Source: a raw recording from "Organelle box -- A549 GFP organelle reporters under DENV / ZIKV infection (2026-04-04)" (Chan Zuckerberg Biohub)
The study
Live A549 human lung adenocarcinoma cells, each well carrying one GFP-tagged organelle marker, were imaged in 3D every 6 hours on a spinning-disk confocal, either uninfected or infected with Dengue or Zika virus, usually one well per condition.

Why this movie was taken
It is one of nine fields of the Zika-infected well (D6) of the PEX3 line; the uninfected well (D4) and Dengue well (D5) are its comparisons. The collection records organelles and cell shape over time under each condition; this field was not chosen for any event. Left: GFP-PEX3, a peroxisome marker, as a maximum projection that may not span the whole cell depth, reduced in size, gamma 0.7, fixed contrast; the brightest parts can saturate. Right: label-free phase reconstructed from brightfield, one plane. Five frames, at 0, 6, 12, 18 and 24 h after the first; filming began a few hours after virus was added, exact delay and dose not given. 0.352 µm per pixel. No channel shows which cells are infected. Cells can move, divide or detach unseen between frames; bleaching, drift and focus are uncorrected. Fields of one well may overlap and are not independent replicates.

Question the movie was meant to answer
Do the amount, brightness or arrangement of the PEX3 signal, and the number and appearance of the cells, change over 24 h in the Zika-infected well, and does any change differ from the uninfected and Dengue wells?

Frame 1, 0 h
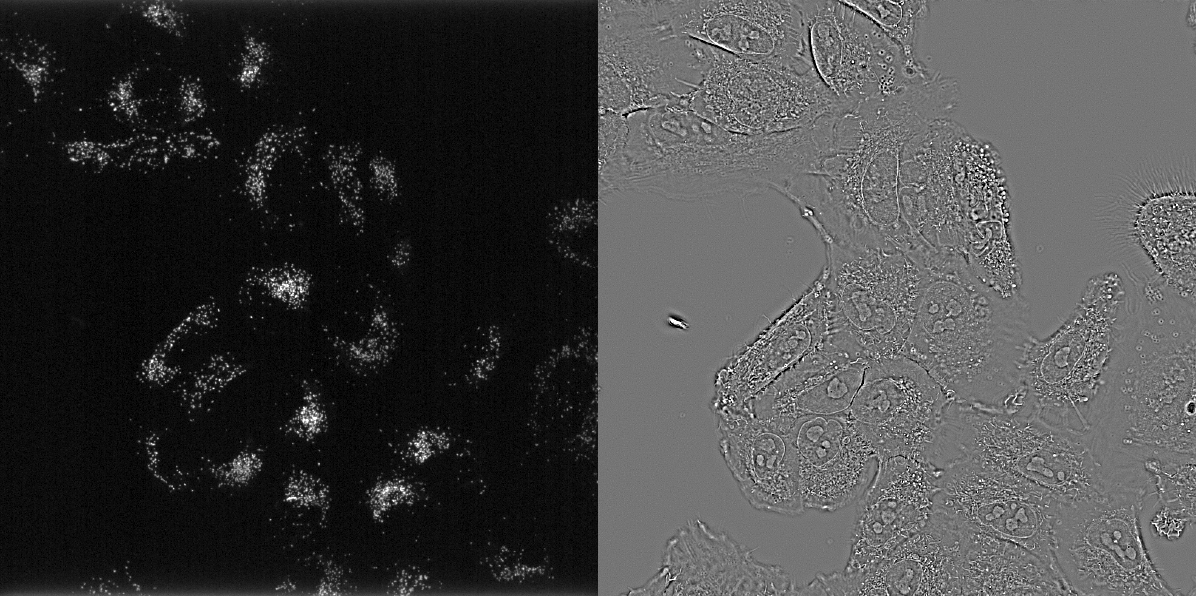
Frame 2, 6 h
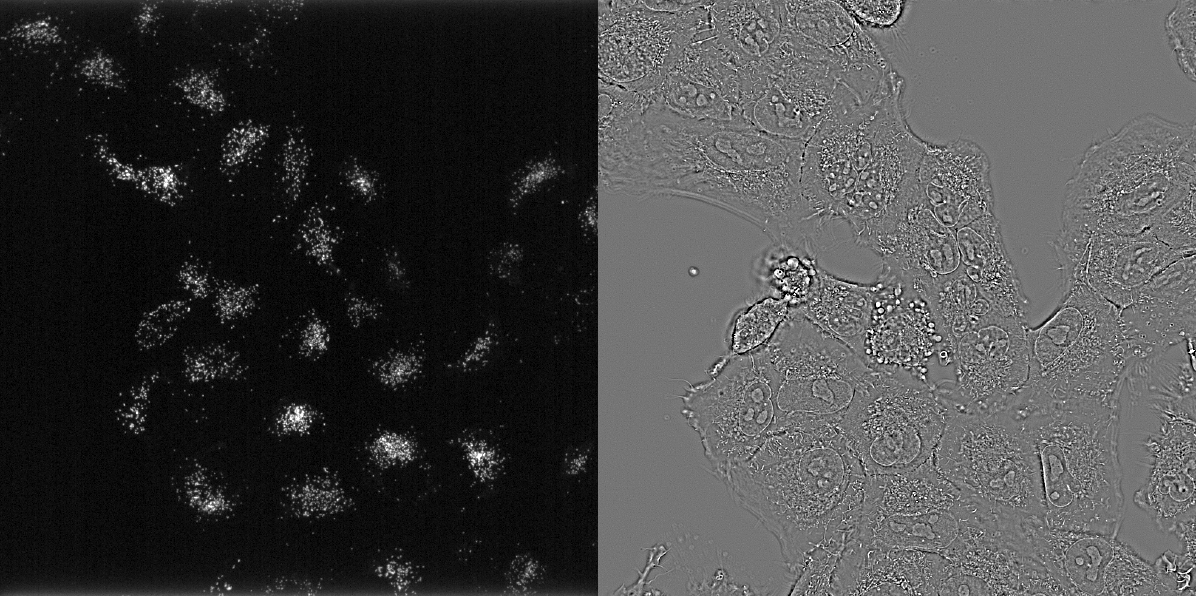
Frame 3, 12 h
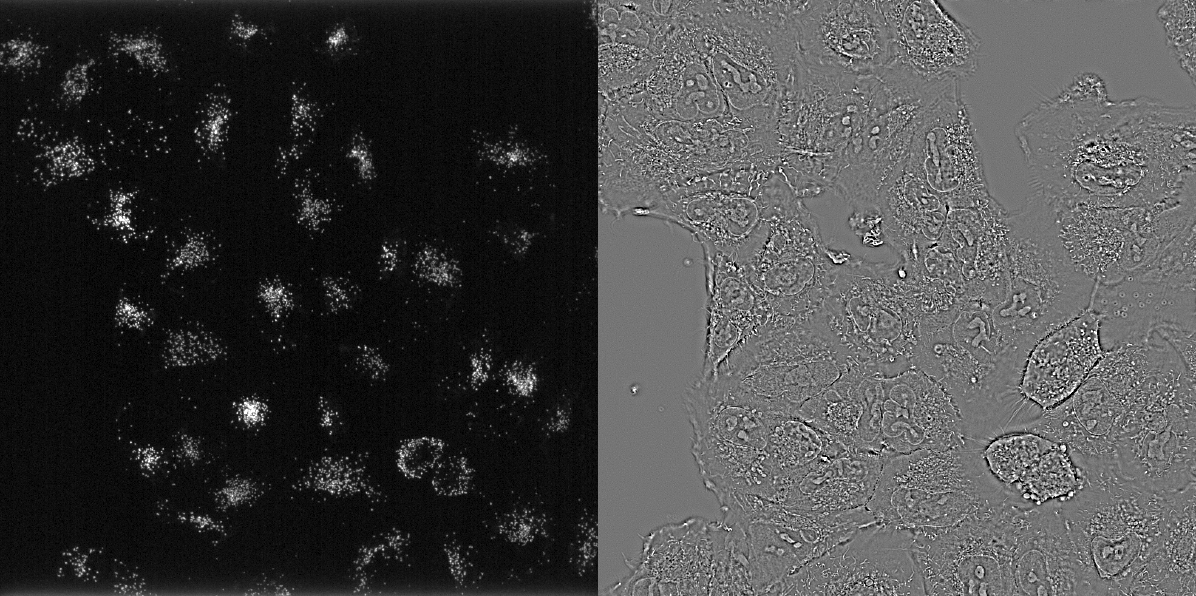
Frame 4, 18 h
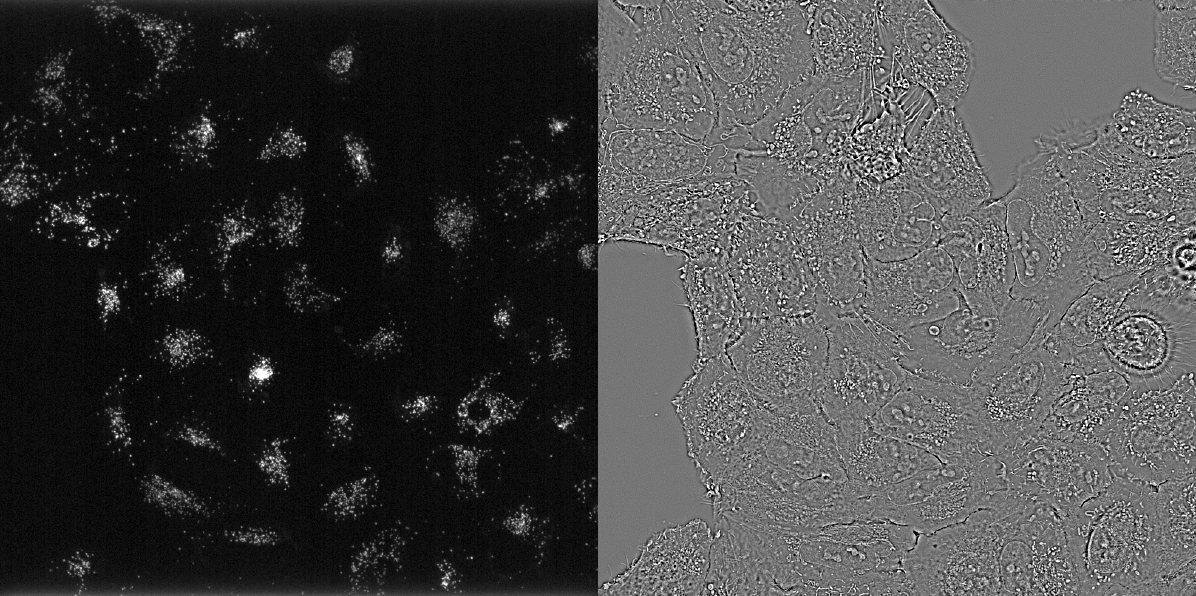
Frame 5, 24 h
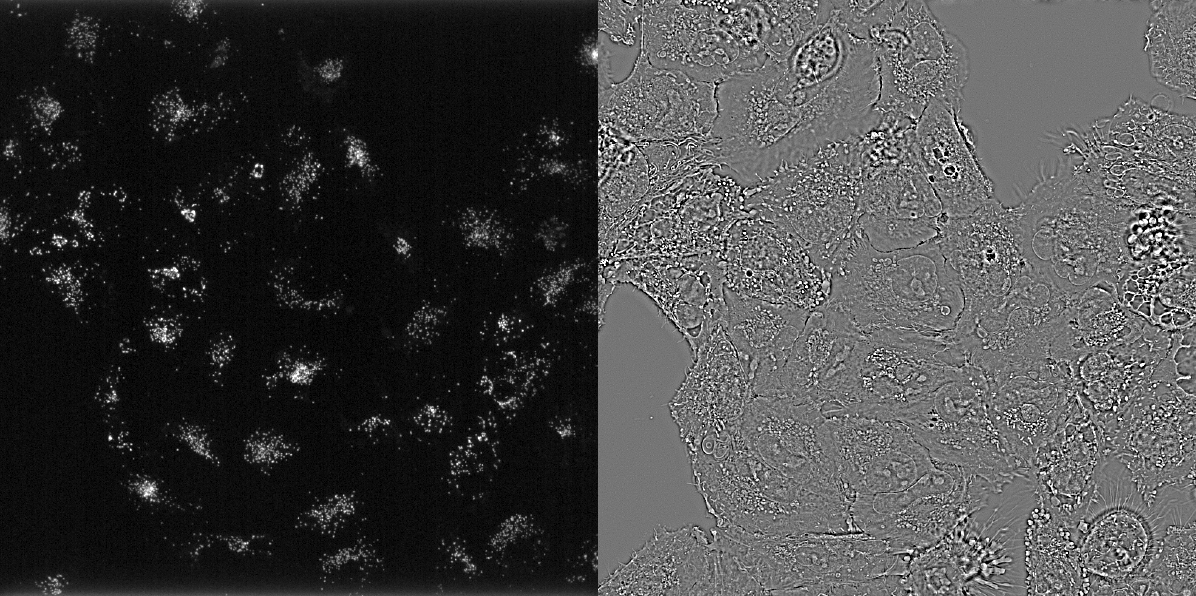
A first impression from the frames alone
PEX3 puncta give way to small bright rings and clumps in coarsely granular cells. Frames: one clear closed PEX3 ring at 18 h becomes several rings and tight clumps by 24 h, in or near cells that turn coarsely granular, while clusters elsewhere stay ordinary. Earlier notes measured rings of about 3 to 5 µm, too small to surround a nucleus, and found them in a second Zika field but not in the uninfected or Dengue fields examined. Known: PEX3 can go to mitochondria when peroxisome biogenesis fails, and excess PEX3 can cluster peroxisomes and trigger pexophagy. Inference: a ring could be peroxisomes packed around a vacuole or lipid droplet, one swollen peroxisome, PEX3 on a swollen mitochondrion or ER vacuole, or a pexophagy intermediate. The background does not predict this geometry, which differs from simple peroxisome loss.

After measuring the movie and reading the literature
Peroxisome marker gathers into small rings and clumps
By 24 hours, seven small rings, arcs or ring-like clumps of a peroxisome marker were scored in two of three Zika-exposed fields and none in two uninfected fields or one Dengue field, but whether each is a true shell, and whether the virus causes it, is not shown.

The deciding test, looking through the z-stack to see whether each ring is a shell, cannot be run here. The best substitute was mixed. When the same dots were scattered at random over about 1.4 µm, compact objects were as common as in the real images or commoner, and high ring scores were frequent. The 18 h ring beat all 20 simulated fields; the best 24 h ring was matched in 2 of 20, and the best ring of the second Zika field in 7 of 12. Since each image is a projection, dots at different depths could therefore produce some of these rings.

What is seen remains distinctive. Peroxisomes are ordinary scattered dots in the gap-edge cells at 6 and 12 h. One tight ring is present there at 18 h, and several rings and holed clumps at 24 h. Rims are beaded and about 1.5-3.5 µm across, too small to surround a nucleus. The cells of that region become granular, but rings and arcs also occur elsewhere in the field.

Every compact object at 24 h was then scored with its origin hidden. Definite rings, arcs or holed clumps numbered 7 structures, in 57 tiles from two Zika fields. There were none in 16 tiles from a third Zika field, none in 17 uninfected tiles and none in 12 Dengue tiles. An earlier gallery agreed. I had already viewed the frames, so blinding was imperfect. Compact objects rise from 7 to 31 and 9 to 26 in the two positive fields, but one uninfected field began at 14, and the contrast is weak at a lower threshold.

Phase and GFP panels need a constant shift of a few pixels. After correction, one ring in the second Zika field wraps a phase-bright sphere about 3 µm wide; the other rings have no clear common core.

The likeliest reading, at about even odds, is that several peroxisomes pack together in a few altered late cells, now and then around a small body. Chance overlap and pexophagy are live rivals. Cause is untested: one well per condition, infection unmarked, one Zika field spared.

The dataset record reports no such result. The nearest paper opened, PMC6678468, reports peroxisome loss in Zika infection; hepatitis C gives larger or tubular peroxisomes. Only the ring geometry would be new, and I found no report of it in a limited search. Original z-stacks scored blind in all nine fields per well, repeat wells, and co-staining for another peroxisome protein, lysosomes, droplets and viral antigen would decide.

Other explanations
1. Chance overlap of puncta in a projection: about 25%. For: jitter results; hole-like gaps in all wells. Against: the 18 h ring beat 20 of 20 simulated fields; blind definite calls are 0 of 29 in controls although the same jitter model predicts high ring scores there too, so that null over-predicts rings.
2. Pexophagy, lysosomal uptake or PEX3-driven clustering: about 20%. For: bright compact clumps in granular cells; human PEX3 is reported to link to pexophagy (PMC12238565). Untested: no lysosome or autophagy marker.
3. One swollen peroxisome, or PEX3 on swollen mitochondria or ER vacuoles: about 5%. For: some nearly closed rims. Against: beaded rims, no network or diffuse membrane signal.
4. On cause, separately: cell sickness, crowding or a well effect unrelated to direct viral action, about 40%. For: one well per condition, ZIKV_2 spared, granular cells, odd nucleus-like bodies in ZIKV_5. Against: uninfected cells gain puncta and crowd by 24 h without definite rings.

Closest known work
Nearest: PMC6678468 (opened, passages read): Zika lowers peroxisome number and PEX3/PEX19 levels in fetal astrocytes and U251 at 24-48 h. Same virus and organelle; loss, not rings or clumps. What is left as new is only the geometry: small beaded rings and clumps in a minority of cells.
PMC8874546 (opened, passages): Zika capsid lowers peroxisome abundance in A549 and sits on lipid droplets. Same cell type; no rings in passages read.
PMC10551450 (opened, sections 3.2-3.5): hepatitis C enlarges or tubulates peroxisomes in 20-30% of Huh-7 cells over days. Closest for a patchy shape change; different virus and shape.
PMC12238565 (opened, passages): excess yeast Pex3 makes peroxisome clusters surrounded by lipid droplets. Same protein; opposite geometry, yeast.
PMC7697661 (opened, passages): vacuoles in Zika-infected neural progenitors; cites ER-derived vacuoles. A possible core; no peroxisomes.
PMC4172262 (abstract only): PEX3 traffics through the ER; bears on rival 3 only.

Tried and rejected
Annulus and filled-basin ring detectors: did not separate wells; a first annulus script gave no output. Compact-object count as proof of active clumping: withdrawn, because random jitter gives equal or higher counts. Ring score as proof against chance: holds only for the 18 h ring. Overlay without registration: rejected. Common phase-bright core for all rings: rejected; only ZIKV_5 y185,x148 is convincing. Two last literature searches were refused at the limit.

